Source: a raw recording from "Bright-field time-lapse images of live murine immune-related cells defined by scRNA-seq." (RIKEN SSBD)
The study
Single live mouse cells were filmed, isolated with an automated cell picker and profiled by single-cell RNA sequencing, which assigned each cell's type. One set covers three cell lines (T cell, leukemia, hematopoietic progenitor), the other primary blood CD4+ T, CD8+ T and B cells. The collection pairs live images with sequencing-defined types.

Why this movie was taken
It is one recording of many, not chosen for any event. It shows one cell assigned to the leukemia line; that the lines were imaged as a mixture is inferred from the file name. Greyscale bright field, Nikon Ti2-E inverted microscope, 20x objective, one focal plane, no fluorescent marker; brightness is optical contrast and depends on focus. 30 frames, 1 min apart, 0 to 29 min. The field is 32 x 32 µm, enlarged 4x (bicubic) to 0.08 µm per pixel, with fixed contrast and no frames dropped or averaged. The crop appears re-centred on the cell, so travel cannot be measured and surroundings may shift. Other objects are unidentified. No treatment or control is recorded; medium, temperature and substrate are unknown.

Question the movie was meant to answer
What do the outline, size, surface and internal texture of this cell look like over 29 min, and do any of them change?

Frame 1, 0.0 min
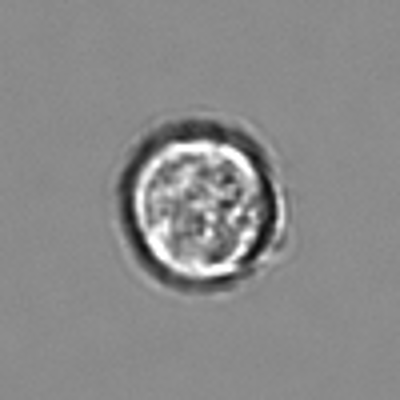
The subject is a single mouse leukemia-line cell, a blood-lineage cell that is probably resting on or only weakly attached to the substrate. In cells of this kind, a thin actin-myosin cortex under the plasma membrane holds the body round, while local weakening or actin growth lets the surface push out blebs, ruffles or short protrusions. A large nucleus usually fills much of the interior, squeezing mitochondria, vesicles and granules into a narrow cytoplasm, where motors and thermal agitation keep them moving. With no treatment recorded, the movie asks how much an undisturbed cell alters its shape, size, surface and texture over 29 minutes.

At the start the cell is rounded and looks intact: its cortex holds a nearly circular outline about 13 µm across to the outer dark border, with a sharp refractile edge and no swelling or collapse. The interior is densely grained, consistent with organelles and chromatin, though no nuclear border can be made out in this unlabelled focal plane. The surface is not uniform, however. On one flank a thin, low-contrast flap hugs the cell just outside the main edge, ending in a small knob. It is probably a bleb or membrane ruffle, but an adhering vesicle or fragment is possible; whether it changes shape or retracts should help decide.

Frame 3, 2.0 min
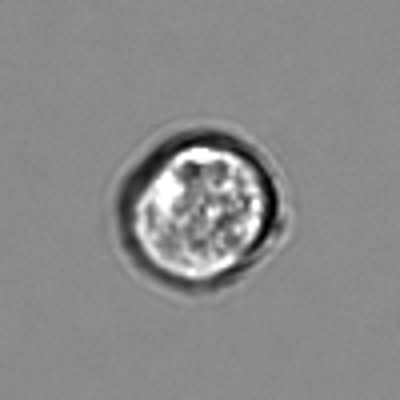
The cell is actively reshaping its surface while keeping its overall size: within two minutes the near-circle becomes slightly angular, with the flank opposite the flap flattening. Uneven cortical tension could do this, with myosin pulling harder or the cortex being stiffer along that stretch, although a slight roll of a loosely attached cell would also present a different profile.

The flap persists on the same flank but changes form, lying thin against the cell at 1 min and then standing out again as a short skirt with a small knob. That modestly favours a live membrane ruffle or bleb over an inert fragment, without settling it.

Inside, the grain rearranges from minute to minute, and a bright patch appears near the flank opposite the flap, then lies beside the flattened edge by 2 min. The flap does not swing round with it, so simple in-plane rotation is unlikely; organelle movement, tilting or lensing by the changing surface are all possible. The edge remains sharp, with no sign of lysis.

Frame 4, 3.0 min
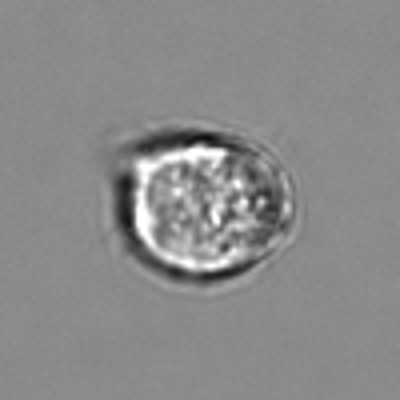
Within one minute the cell breaks its rounded symmetry and becomes two-ended. On the flank that carried the flap, the thick refractile rim gives way to a broad, thin-edged lobe, and internal grains reach almost to the new margin, so this part is probably low and filled with cytoplasm rather than bare membrane. Against the fixed background, though, the lobe's outer margin gains only about 0.3 µm, while the opposite margin moves out by 1 to 1.5 µm. A spread, attached lobe exposed as the thick body leans away therefore fits at least as well as a bleb or actin-driven lamella pushing forward.

The opposite side, flattened earlier, has drawn into a corner with a faint blurred extension. This resembles the contracted rear of a polarising blood cell, where myosin usually concentrates, but a tether to the substrate could pull out the same point. A tilt could contribute too. The cell's centre lies only about 1 µm from its starting place, so this is a change of shape rather than travel.

The lobe forming where the flap sat makes an inert fragment less likely and favours active surface. The bright patch beside the flattened edge has dispersed, suggesting it was transient lensing or shifting contents rather than a fixed structure.

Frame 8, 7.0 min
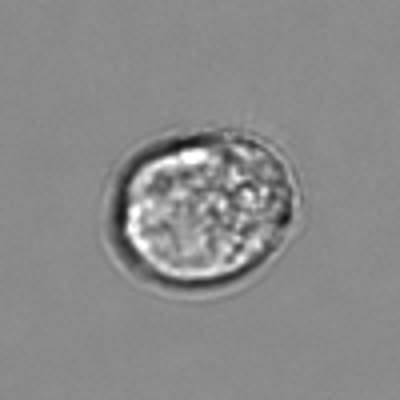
The cell keeps the same polarity for four minutes while continually remodelling its lobe. The lobe stays on its original flank and widens by 5 min. At 5 and 6 min a step in the outline separates it from the rounder cell body, and by 7 min this shoulder has merged into a smooth oval. Its outer margin stays within about 1 µm of the same place on the substrate, while the opposite margin shifts by 2 to 3 µm, and the cell's centre ends less than 1 µm from where it was at 3 min. The lobe is probably a thin, attached region; it is not carrying the cell forward.

Coarse grains are more evident in the lobe while the opposite body looks smoother, most clearly at 6 min. Organelles may have gathered there, leaving the nucleus in the thicker body, but a flatter region would also show its granules more clearly. Amoeboid leukocytes usually carry the nucleus forward with organelles behind it [PMC12307229], so this layout does not itself identify the lobe as a front. A lobe this persistent fits poorly with one simple bleb, which other cells typically retract over 1 to 2 min [PMC4632591]; sustained spreading or repeated blebbing fits better.

The rear corner is gone at 4 min, a point and notch appear elsewhere on the rear at 5 min, and the rear is smooth again from 6 min. This weakens the idea of a fixed tether and favours brief local contractions or short-lived attachments.

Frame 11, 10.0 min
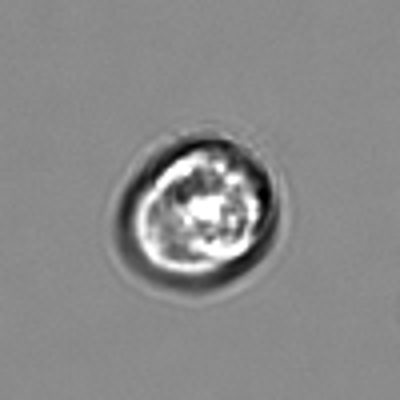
The cell loses its exposed lobe and rounds up, giving up the two-ended shape it had held since 3 min. At 8 min the grainy lobe is still visible and the rear has again drawn into a sharp corner with a faint blurred extension. By 9 min the corner is gone, and the lobe is a thin, dark-grained cap outside a newly defined bright edge of the rounder body. At 10 min the cap has gone and a thick refractile rim encloses nearly the whole cell, which is now shorter along its former long axis.

The shortening comes mainly from the rear. Between 9 and 10 min the rear margin moves in by about 2.4 µm, while the lobe-side margin stays within about half a micrometre of its place. The thick body has therefore probably drawn up to or over a lobe whose outer edge stayed put. Cortical contraction toward an attached lobe, or recoil after loss of a weak rear attachment, could do this. The recurring corner supports short-lived rear contractions or attachments.

The smaller outline need not mean lost volume, since a rounder cell stands taller. The bright central patch and stronger contrast may be lensing by that shape, but a focus shift or tilt is possible. No rupture is seen.

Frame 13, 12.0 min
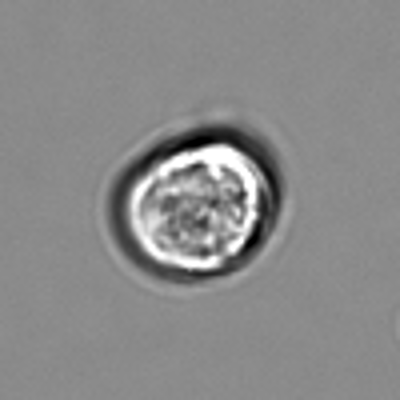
The cell stays without an obvious lobe, so the loss seen at 10 min is a state held for at least two minutes rather than a momentary recoil. It does not stay equally round, however: by 12 min the outline has become a short oval, about 1.2 times longer than wide, and covers about a tenth more area than at 10 min. Cortical tension has probably become uneven again, although a small focus change or tilt, suggested by the broader dark border, could account for part of this. The more continuous bright inner rim fits steep sides.

The surface is not quiet. At 11 min a thin, faint layer lies just outside the main edge along one flank, and at 12 min fine layered lines remain there while the outline becomes slightly angular, with one side flattened. Low membrane folds or a shallow ruffle are likely, perhaps the remains of the lobe beneath the edge of the body, but overlapping edges of a tilted cell could look similar. The cell's centre moves about 2 µm between 11 and 12 min, as expected if it is only loosely held.

The bright central patch breaks up by 11 min and the grain is more even by 12 min, which favours transient lensing or shifting contents over a stable organelle. There is no sign of lysis.

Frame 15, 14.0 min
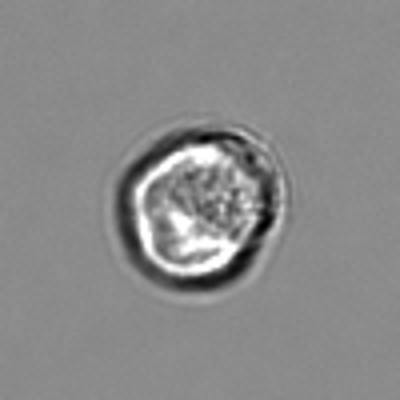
The cell ends its lobe-free pause and shows a small protrusion, which is still present at 14 min. At 13 min the thick refractile rim opens along the flank where fine layers lay at 12 min, and grainy contents reach almost to the margin. By 14 min a shallow, translucent cap holding a dark granule lies there, outside the main body. The flank's outer margin does not advance on the substrate over these two minutes and even falls back by about 1 µm, so the thick body has probably slid off a thin layer as much as cytoplasm has pushed out. A real membrane layer on this flank is therefore more likely than overlapping edges of a tilted cell.

Away from the cap, the margin draws into a sharp point with a gap in its dark border at 13 min, then rounds off by 14 min. This again fits a brief contraction or short-lived attachment.

A bright wedge appears inside, away from the cap, by 14 min. It could be lensing or shifted contents, as could the earlier patches. The dark granule may be the spot seen deeper inside at 13 min, but one-minute sampling cannot prove it. Overall size is little changed.

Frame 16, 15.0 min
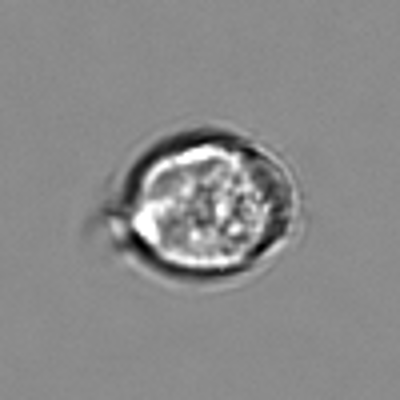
The cell repolarises within a minute. It narrows into an oval with a broad lobe at one end and a pinched point at the other. The shallow cap seen at 14 min has widened into a thin, dark-toned lobe. Its outer margin does not advance on the substrate, however; it falls back by about 1 µm while the pinched end reaches 3 to 4 µm beyond the rounded body, so the lengthening is mostly at the rear.

At that end, the dark border opens at a sharp corner and a small, blurred knob and faint extension lie just beyond it. This repeats the lobe-and-corner pairing of 3 and 8 min, which fits actomyosin contraction at the rear with the lobe holding on at the other end. The extension is probably a tail-like membrane projection or a tether being stretched, but a small bleb or adhering fragment is possible.

The bright wedge has given way to scattered bright spots and a bright patch at the corner, where the steep, pinched surface may be focusing light. Coarser grains lie toward the lobe, perhaps organelles shifting that way, though tilt could contribute.

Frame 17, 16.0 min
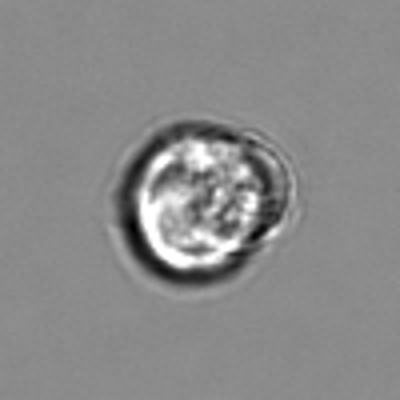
The cell lets go of its pinched rear within a minute but keeps its lobe. The corner, knob and faint extension have gone, and a smooth, thick-rimmed arc replaces them. Either rear contraction relaxed and membrane was reabsorbed, or a stretched tether released; the knob could also have detached or left focus. The loss fits the short-lived corners seen earlier.

The body rounds mainly by widening across its short axis, as expected if a local squeeze eased, though the thicker rim may partly reflect a focus change or taller sides. The lobe persists on its flank as a shallow cap with fine layered lines, separated from the body by a dark arc and a step at one end. Its outer margin is essentially where it was at 15 min, so the cap may look narrower because the thick body has come closer to it rather than because the lobe has withdrawn. A similar cap at 9 min came just before full rounding, but this frame alone cannot show whether the same will follow.

Bright patches inside have rearranged again, consistent with shifting contents or lensing.

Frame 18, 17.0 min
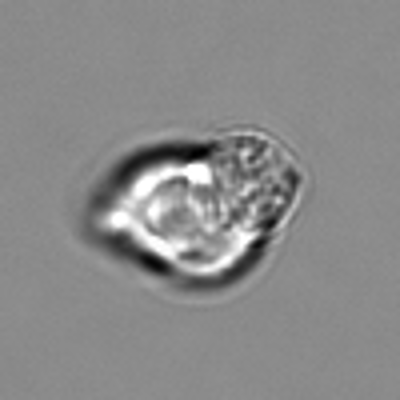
The cell repolarises strongly within a minute: the shallow cap becomes a broad, grain-packed lobe while the opposite end pinches to a point. The cap's layered lines and dark inner arc give way to a thin-edged, slightly angular lobe. The cell lengthens mainly at the rear: the pinched end moves out by about 3 µm over the substrate, while the lobe's margin gains only about 1 µm. The thick body has probably been drawn off a lobe that stays attached, exposing its granules, although rear actomyosin contraction could also have pushed some cytoplasm into it.

The body behind the lobe keeps its thick refractile rim and contains a smoother, rounded area. It could be the nucleus staying in the thicker part, but lensing by the steep surface could give the same border. The rear point has a bright spot and a blurred tip, consistent with light focused by a pinched surface that may lie out of the focal plane. Its return after a smooth minute again favours repeated contraction or short-lived attachment over a fixed tether.

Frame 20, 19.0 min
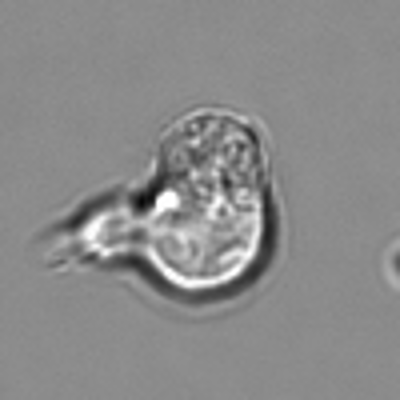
The cell draws its pinched rear into a true tail, and its body swings around the lobe, so the lobe and tail now stand at a steep angle. At 18 min the point thickens into a blunt stub with a notch on one side. By 19 min the stub has become a tail reaching about 7 µm beyond the rounded body, with a waist at the body and fine threads at its tip. It resembles the uropod of a migrating leukocyte, and the threads are probably retraction fibres. Myosin may be squeezing it, but a lingering attachment can stretch a tail too: in T cells with rear contraction inhibited, long tails stay stuck while the body moves on [PMC2808253]. Here the body shifts nearly 5 µm between 18 and 19 min. The tail's tip slides sideways by a similar distance, so any attachment is weak.

The lobe itself stays within about 2 µm of the same place from 17 to 19 min. Its old flank regains a thick refractile rim because the body now lies on a different side of it. A pivot of the body about an attached lobe explains this more simply than a new front opening on a neighbouring flank, although some local actin growth could contribute.

The smooth rounded area at 17 min has not kept a clear border, so it cannot be identified as the nucleus.

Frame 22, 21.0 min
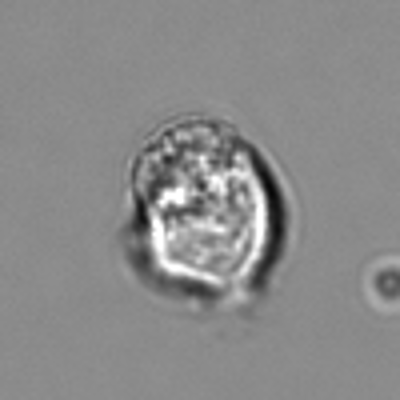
The cell keeps its tail for another minute and then loses it, ending more compact and with a rear point now almost opposite the lobe. At 20 min the tail still reaches about 7 µm beyond the body, but it has thickened into a rounded knob and its threads have blurred; cytoplasm has probably pooled in it. By 21 min only a blurred, out-of-focus shadow marks that flank. In the same minute the body jumps about 4.5 µm, almost directly away from the tail. This recoil fits release of attachments at the tip, letting cortical tension draw the tail into the body; a tail pulling in while still anchored would have dragged the body toward it. No matching fragment lies where the tail was, and the small round particle nearby was already in view while the tail was still out. A piece that left focus cannot be excluded.

The new rear is a sharp corner with a gap in its dark border and a faint extension. Myosin contraction may have shifted there, or the tail remnant may have swung round.

The lobe, still coarse-grained, stays within about 2 µm of its place while the body crosses past it, so its apparent spread toward the former tail side again fits a body pivoting on an attached lobe. The lobe survives the tail's loss, which supports partly independent control of the two ends.

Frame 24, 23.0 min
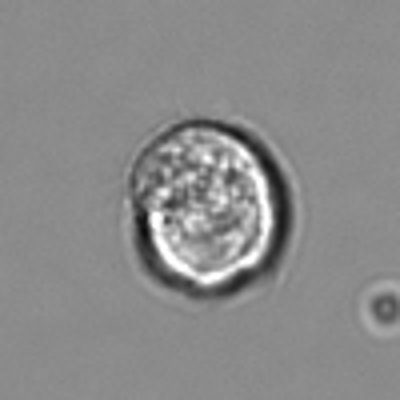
The cell gives up most of its polarity, relaxing its rear first and then showing less of its lobe. By 22 min the sharp rear corner, its faint extension and the blurred shadow of the old tail have gone, leaving a smooth, egg-shaped body with a continuous thick rim around the rear. No matching fragment lies nearby, which favours reabsorption of the tail, though one could have left focus.

The lobe is still broad at 22 min, with coarse grains toward it and smoother contents behind. By 23 min the bright rim has extended around much of that end, confining the thin-edged lobe to one flank, and the grain is more evenly spread. The lobe and its leading margin keep their place while the cell's centre shifts by nearly 2 µm to the other side, so the steep body has probably moved relative to an attached lobe rather than the lobe being pulled in; tilt could contribute. The rear relaxing while the lobe persists resembles 15 to 16 min and again suggests partly independent control.

The rear is slightly angular again at 23 min, with a shallow notch beside it, perhaps a weak new contraction. The bright patch by the lobe's shoulder fades, consistent with lensing there. Size is little changed.

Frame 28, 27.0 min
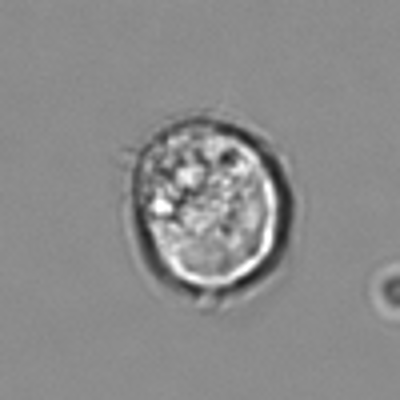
The cell stops short of full rounding and shows a broad lobe again, so the loss of polarity at 23 min was only partial. At 24 min its rear angle and notch have smoothed, while the thin-edged region is centred on the end opposite the rear. By 25 min this end bulges beyond a shoulder and fills with coarse grains; at 26 and 27 min the grainy region lies more toward the earlier lobe's flank. The thin region stays within 2 to 3 µm of the place it held before while the body rocks by 1 to 2 µm between frames, so slight body roll or pivoting probably explains much of this shift, with actin growth or cortical weakening as a possible contributor.

Smoother contents stay toward the rear from 25 min, and the grain is clearly coarser in the lobe half. Organelles may gather in the lobe while the nucleus lies in the thicker body, but a flatter lobe would also show its granules better, and no nuclear border is clear. A bright patch recurs on the lobe flank from 25 to 27 min, consistent with a vesicle or lensing at the shoulder.

At 27 min a tiny knob appears outside the rear with a gap in the dark border, while faint threads stand off the lobe's flank. These may be a small bleb or tether and fine membrane projections. Overall size changes little.

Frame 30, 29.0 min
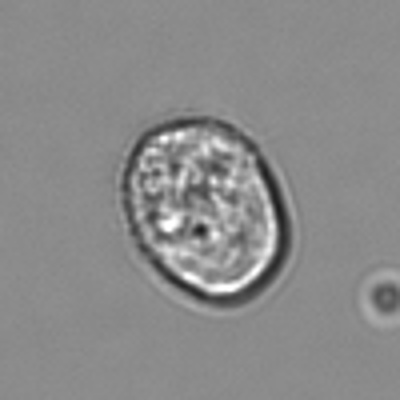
The cell ends the movie still polarised, turning its lobe from a local bulge into a broad end that takes up much of the body. At 28 min the rear knob has gone and the threads have thinned to a few faint ones, and a thin-edged, granule-filled lobe bulges from one flank against a thick-rimmed body. The knob was probably reabsorbed, though it could have detached. By 29 min the shoulder has merged into a smooth oval, longer and narrower, with coarse grains spread farther rearward.

The oval probably forms as the body flattens and spreads at the lobe end while cortical tension narrows the rest. The thinner rim would fit lower, flatter sides; a nearby still particle keeps the same appearance, so a general refocusing is unlikely, although the cell could tilt. The bright patch on the lobe flank splits and re-forms, and a dark spot appears beside it, so neither need be a fixed organelle.

Over 29 min this intact cell lost and rebuilt its two-ended shape within minutes, fully or in part, without dividing or lysing. These cycles moved it little: its centre ends about 5.5 µm from where it began, less than half its own width, with the largest step when the tail was released.

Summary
This leukemia-line cell behaves like a weakly attached, amoeboid blood cell that rocks and pivots around one thin, grainy lobe. Its cortex probably holds the body round under myosin tension, the lobe is probably a spread region held to the substrate, and contraction or a lingering attachment pinches the opposite end. No molecule was imaged, so that mechanism is inferred.

The cell began nearly round with a thin flap (0 min), then became two-ended by 3 min, with a grainy lobe on the flap's flank. The lobe was covered or drawn under as the body rounded by 10 min, and stayed hidden until about 12 min. A small protrusion at 13 to 14 min grew into renewed polarity at 15 min. The rear relaxed at 16 min, pinched again at 17 min, and had extended a tail about 7 µm long by 19 min. The tail was still that long at 20 min and gone by 21 min, while the lobe persisted. Polarity weakened at 23 min, then recovered, leaving a smooth oval at 29 min. The cell neither divided nor visibly lysed.

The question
The movie answers it clearly for outline and surface, and partly for size and texture. The outline alternates between round (0, 10 min) and polarised (3, 15, 17, 19, 21 min), ending oval (29 min). The surface forms flaps, lobes, corners, a tail and fine threads. Apart from the tail, the body measures roughly 12 to 16 µm across to the outer dark edge, most compact at 10 min and longest at about 5 to 6 and 29 min; one focal plane cannot show whether volume changed. The texture stays grainy but rearranges between frames, with coarse grains most evident in the lobe (6, 21, 27 min). Some of its bright patches may be lensing or focus effects. Travel can be judged after all, against a faint fixed background pattern and a still particle: the centre shifts about 1.5 µm per minute back and forth, but ends only about 5.5 µm from its start. In two other recordings of the same line, a quiet round cell shifted about 0.3 µm per minute and another, with repeated tails, ended 26 µm away.

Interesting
1. The lobe did not lead the cell. From 0 to 18 min the lobe-side margin stayed within about 1 µm of one place, except for slightly larger shifts of up to 2 µm after 12 min, while the opposite margin moved by several micrometres. The lobe seemed to appear and vanish mainly as the thick body slid off and onto it. Confidence is moderate, because the lobe's contact with the substrate was not seen. Interference reflection or TIRF imaging would show whether it is attached.

2. The apparent turn of polarity by about a right angle between 17 and 21 min was the body swinging around a lobe that stayed within about 2 µm, and when the tail vanished the body jumped about 4.5 µm away from it, as if an attachment had released. The rear also relaxed while the lobe persisted at 15 to 16 and 21 to 22 min, so the two ends may be partly independently controlled. Confidence is moderate to high for the movement and low to moderate for its cause. Actin and myosin reporters with ROCK inhibition would test the role of contraction.

3. Coarse grains were clearest in the lobe while the thicker body looked smoother, perhaps organelles lying apart from the nucleus, or simply a flatter region showing its granules better. Amoeboid leukocytes usually carry the nucleus forward and organelles behind [PMC12307229], so the lobe may not be a true front. Confidence is low, since no nuclear border was reliable. Nuclear and mitochondrial dyes would settle it.

